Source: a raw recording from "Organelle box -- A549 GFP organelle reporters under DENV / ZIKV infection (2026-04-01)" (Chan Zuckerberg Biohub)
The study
Live A549 human lung adenocarcinoma cells, each well carrying one GFP-tagged organelle marker (SEC61B, TOMM20, EEA1 or CLTA), were imaged in 3D every 6 h on a spinning-disk confocal, either uninfected or infected with Dengue or Zika virus. Virus dose is not given; filming began a few hours after virus was added to the infected wells.

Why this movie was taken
It is one of 6 uninfected control fields (well B2) for the TOMM20 marker, alongside 17 Dengue and 16 Zika fields; it was not chosen for what it shows. Left panel: GFP-TOMM20 (mitochondrial outer membrane), but GFP was not recorded in any of the 4 frames, so this panel is black and says nothing about mitochondria. Right panel: label-free phase of the same field, one plane, reconstructed from brightfield. Frames are at 0, 6, 12 and 18 h after the first; 0.352 µm per pixel, each panel about 210 µm wide. Cells may move, divide or detach unseen between frames. Drift and focus were not corrected. Fields of one well may overlap and are not independent replicates. The archive's machine-predicted nucleus and membrane channels are not shown.

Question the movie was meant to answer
Without virus, what do the cells' number, shape, spread and arrangement look like over 18 h, as a baseline for the infected wells?

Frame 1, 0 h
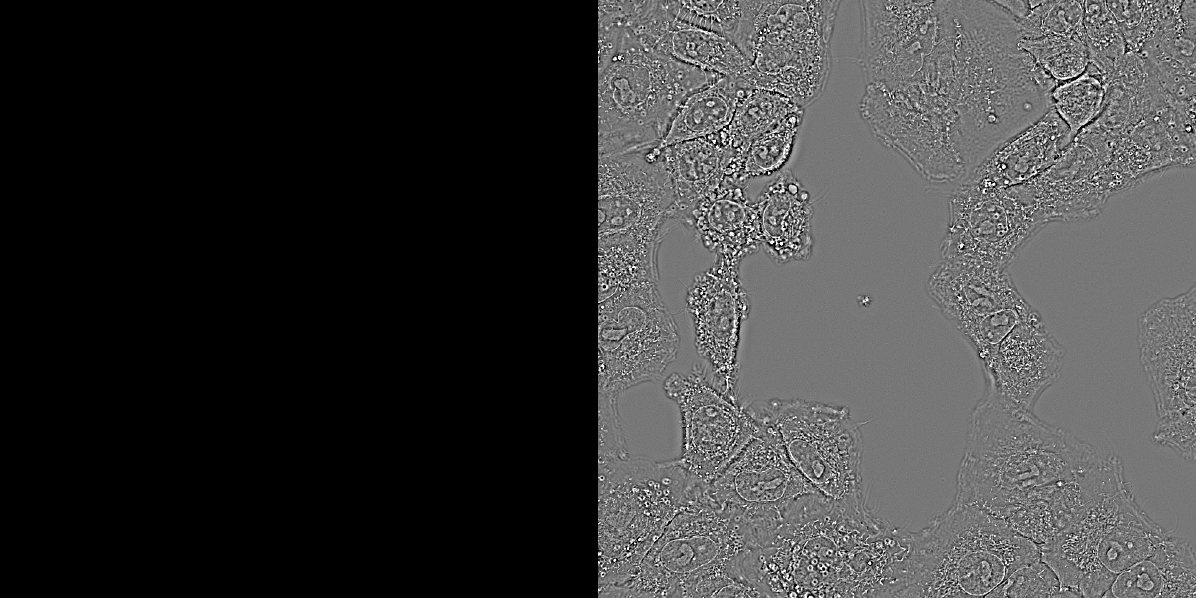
These A549 cells are a subconfluent epithelial population, derived from a human lung adenocarcinoma, that has attached, spread and joined into strands and islands with bare substrate between them. Each cell balances adhesion to neighbours against actin-driven spreading into free space. In culture, A549 cells typically crawl and divide about once a day, so 18 h should allow many, but not all, to divide. With no virus, this field shows how far growth and movement alone reshape the population, the baseline for judging rounding, loss or retraction in Dengue- or Zika-infected wells. GFP-TOMM20 was not recorded, so mitochondria cannot be assessed; contrast here comes from refractive index.

At this first time point most cells look well attached and in interphase, with smooth nuclear outlines, prominent nucleoli and granular cytoplasm around the nucleus. Many spread thin lamellae into the gaps, while others, such as the spindle-shaped cell bridging two groups and a compact cell wedged among neighbours, are narrower and probably thicker. Fine processes at free edges may be filopodia or retraction fibres. Several cells hold clusters of ring-like vesicles, perhaps lipid droplets or lamellar-body-like organelles, so vesicle-rich cytoplasm already exists without infection. I see no clear mitotic rounding or widespread blebbing.

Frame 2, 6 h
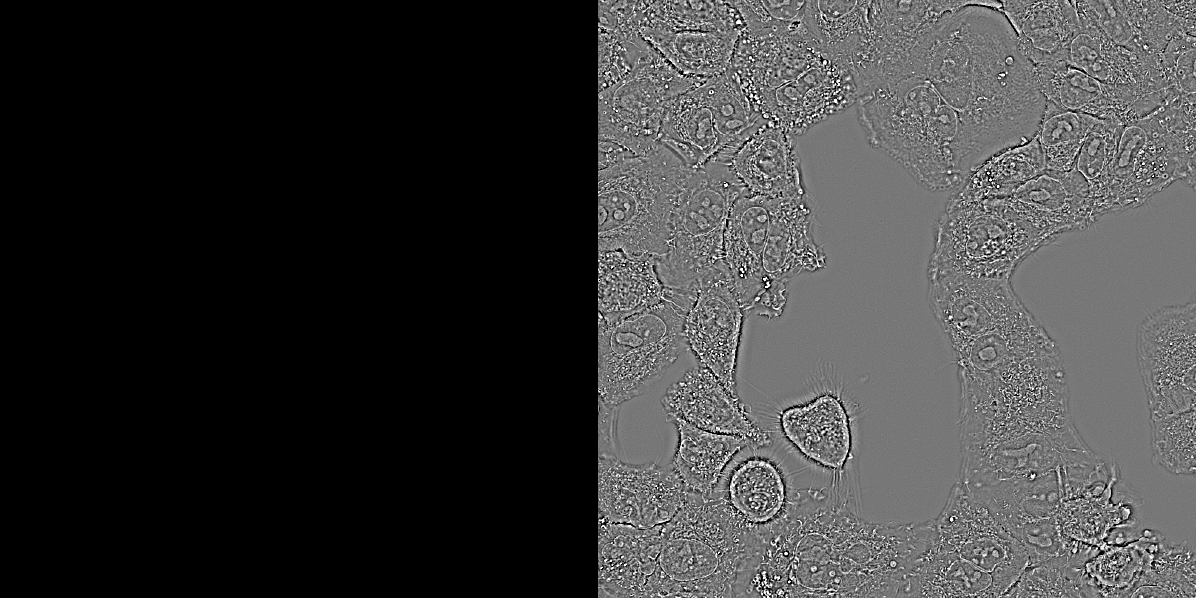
The population is advancing into free space while several cells give up their spread shape. Bare substrate falls from about 28% to 22% of the field. Where flat interphase cells bordered the gap at 0 h, one is now round and another compact and roughly triangular, both ringed by fine straight fibres, probably retraction fibres still anchored to the former footprint. Smooth outlines without blebs and no visible nuclear outline favour mitotic rounding, in which cortical actomyosin tension and osmotic swelling lift the cell as focal adhesions disassemble [PMC7423972]. Neither shows a clear metaphase plate, and interphase cells losing adhesion also round up and leave retraction fibres [PMC10165398], so simple retraction remains possible. A third, thick cell at the edge of the left-hand group also lacks a nuclear outline and trails fibres.

On the strand across the gap, two adjacent cells meet at a narrow contact and carry rounded bulges, probably blebs, on their outer edges. An overlapping field of the same well caught the same pair with larger blebs, so their surfaces were changing quickly. Daughters re-spreading after division are the likeliest reading, though stressed or dying cells would also bleb. The former spindle-shaped bridging cell has broadened and now contacts the left-hand group, and the upper of two small gaps there has closed. Smaller, closely packed nuclei in the group beyond the central strand suggest division or crowding. Rounding and blebbing are therefore not specific to infection.

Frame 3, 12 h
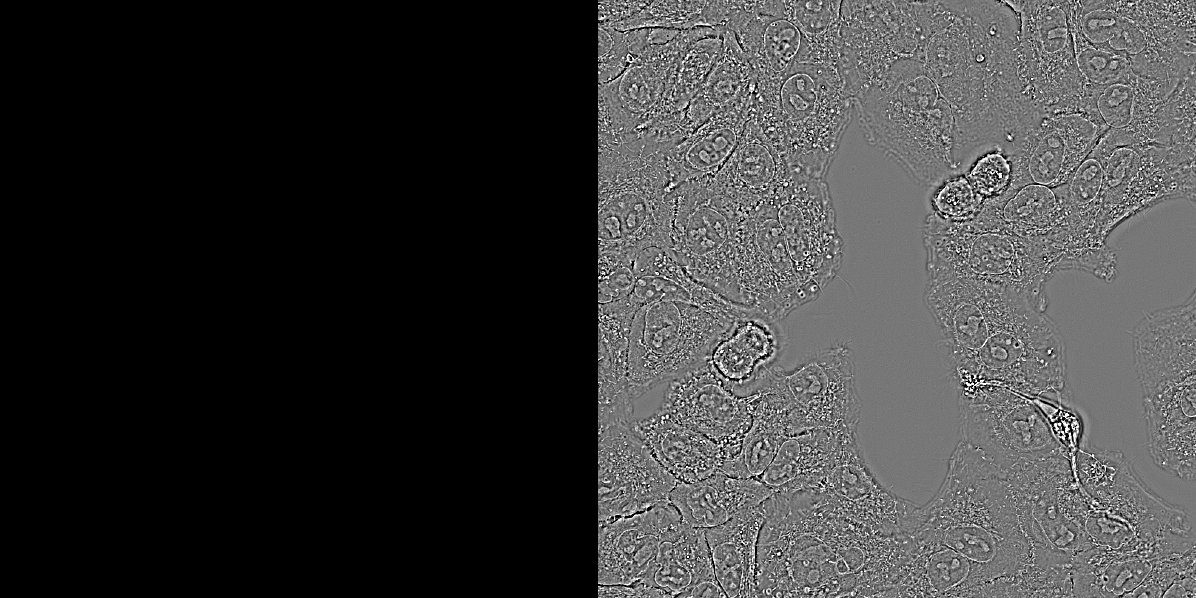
The uninfected cells are dividing and spreading into free substrate, with bare area down to about 15% of the field. Where the former bridging cell lay, a cell has a waist between two lobes, as expected when an actomyosin ring draws in the cleavage furrow. An overlapping field of the same well shows the same cell with a shallower waist, as expected if the furrow was moving. On the upper central strand, two rounded cells pressed together are probably newly separated daughters. Furrowing usually takes well under an hour, so each is a snapshot.

The round and triangular cells of 6 h are gone as such. Four flat cells with smooth nuclei, two of them closely paired, now fill that area and extend a lamella into the gap, where two interphase nuclei had lain at 0 h. That is the number expected if both cells divided, which strengthens the mitotic reading for each, though lineage is unproven and cells could have moved in. The thick cell at the edge of the left-hand group has likewise given way to closely spaced small nuclei. Spread, nucleated cells also occupy the blebbing pair's site, which fits daughters that recovered and re-spread.

Beside them, a thin, highly refractile, vacuolated cell with long processes lies over or between its neighbours. It could be stressed, dying or poorly attached, so occasional abnormal cells belong to the uninfected baseline.

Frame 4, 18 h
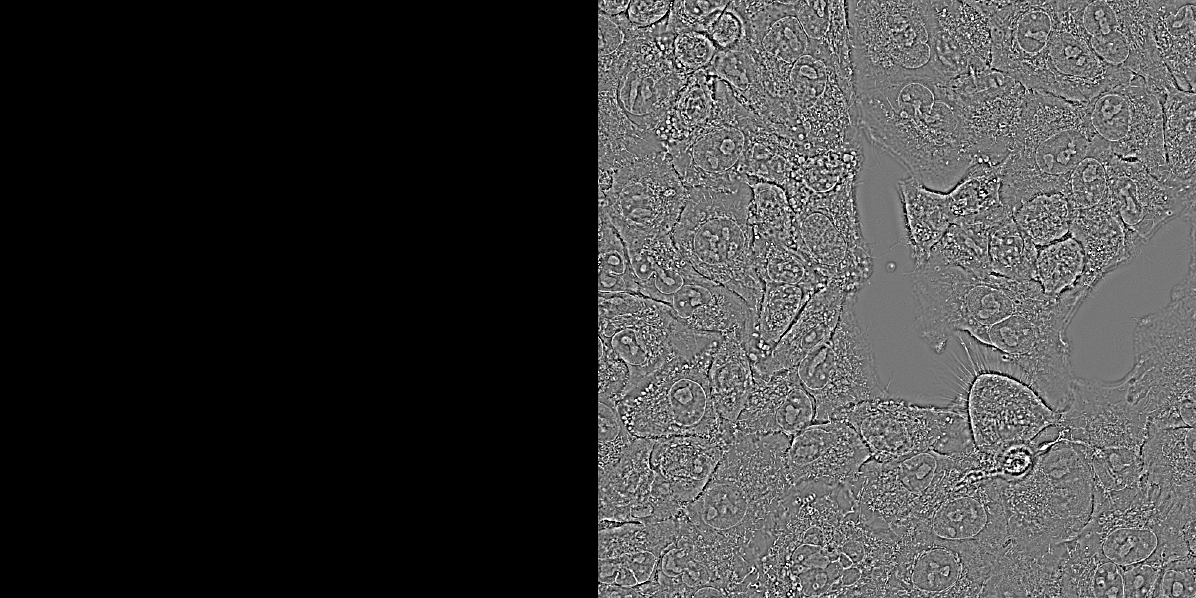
The uninfected sheet is closing its gaps through spreading, migration and probably division; bare substrate is down to about 5% of the field. The left group and central strand now face each other across a narrower cleft whose lower end has filled with cells, and the right-hand island has merged with the strand beneath a smaller gap. The last small hole in the left group is also closed.

Flat interphase cells occupy the site of the waisted cell, consistent with completed cytokinesis. Compact, angular cells with taut, concave edges lie where the two rounded cells were, probably daughters re-establishing adhesions. Deep inside the upper left group, away from any free edge, two rounded cells pressed together are probably new daughters, and a compact pair beside the right-hand gap, split by a dark cleft, may be another. Division is therefore not confined to the free edges, though ancestry is unproven.

At the cleft's lower end, a smooth, thick cell without a clear nuclear outline trails straight fibres across bare substrate. It may have retracted to enter mitosis, as the similar cells at 6 h probably did, but no chromosome plate is clear. Beside it, a small refractile body with a beaded process may be the earlier vacuolated cell collapsing, which would favour death. Without virus, then, the baseline is increasing cover with transient rounding and rare degeneration.

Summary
A549 cells hold together through cell-cell contacts while free-edge cells spread and crawl into bare substrate. Dividing cells temporarily give up that spread shape. At 0 h the population forms strands and islands of mostly interphase cells around wide gaps. By 6 h two formerly flat edge cells, one round and one triangular, are ringed by probable retraction fibres, a third cell has thickened, and a blebbing pair are probably new daughters. By 12 h four flat nucleated cells fill the area of the first two, one cell has a cleavage-like waist, and two rounded cells sit together as probable daughters. By 18 h flat or angular cells fill those sites, another rounded pair lies inside the left group, the central cleft has narrowed and the right-hand island has joined the strand. One more cell has retracted, perhaps before mitosis, beside a refractile body that may be dying. Spreading, migration and probable division together close the sheet, but six-hour sampling hides ancestry and most mitoses. GFP-TOMM20 was not recorded, so mitochondrial behaviour remains unknown.

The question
This movie answers it partly. Without virus, bare substrate falls steadily, from about 28% of the field at 0 h to 22%, 15% and 5% at 6, 12 and 18 h. Visible nuclei rise from roughly 40 to roughly 70, counted by eye. That is about what a reported A549 doubling time near 24 h [PMC7781920] would give, but cells crossing the field edges could contribute, so birth, death and migration rates cannot be separated. Most cells stay flat with intact nuclear outlines. Rounding, retraction or blebbing affects only a few cells per frame (6, 12 and 18 h), and the 6 and 12 h cases appear to give way to spread or compact, angular cells. The 0 and 18 h frames show the change in arrangement best. Two other uninfected fields of this well close in the same way, from about 30% and 28% bare to 12% and 6%, so the trend is not peculiar to this field. They share one well, however, and cannot define normal variation or show a viral effect.

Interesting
First, a large cell near the bottom edge, left of centre, seems to contain several clustered or lobed nuclear profiles in all four frames, as do very flat cells at the top. These could be multinucleate or polyploid cells after failed cytokinesis, though overlap is possible. Confidence is moderate; DNA and membrane staining in 3D would test it.

Second, ring-like vesicles thin out after 0 h in that same large cell, yet other cells along the left group's edge are vesicle-rich at 18 h, and in another uninfected field two cells' large droplets become more numerous or bigger over 18 h. Lipid storage may therefore vary from cell to cell rather than fall across the culture, although focus or cell thickness could explain some changes. Confidence is low; neutral-lipid and lamellar-body dyes, imaged through depth, would help.

Third, one retracted cell at 6 h and the one at 18 h are triangular, whereas another at 6 h is round; all have straight fibres left on the substrate. Residual adhesions may shape mitotic entry and guide daughter re-spreading, or the triangular cells may simply be contracting. Confidence is moderate for retraction and low for guidance; imaging histone, actin and integrin every few minutes could decide.

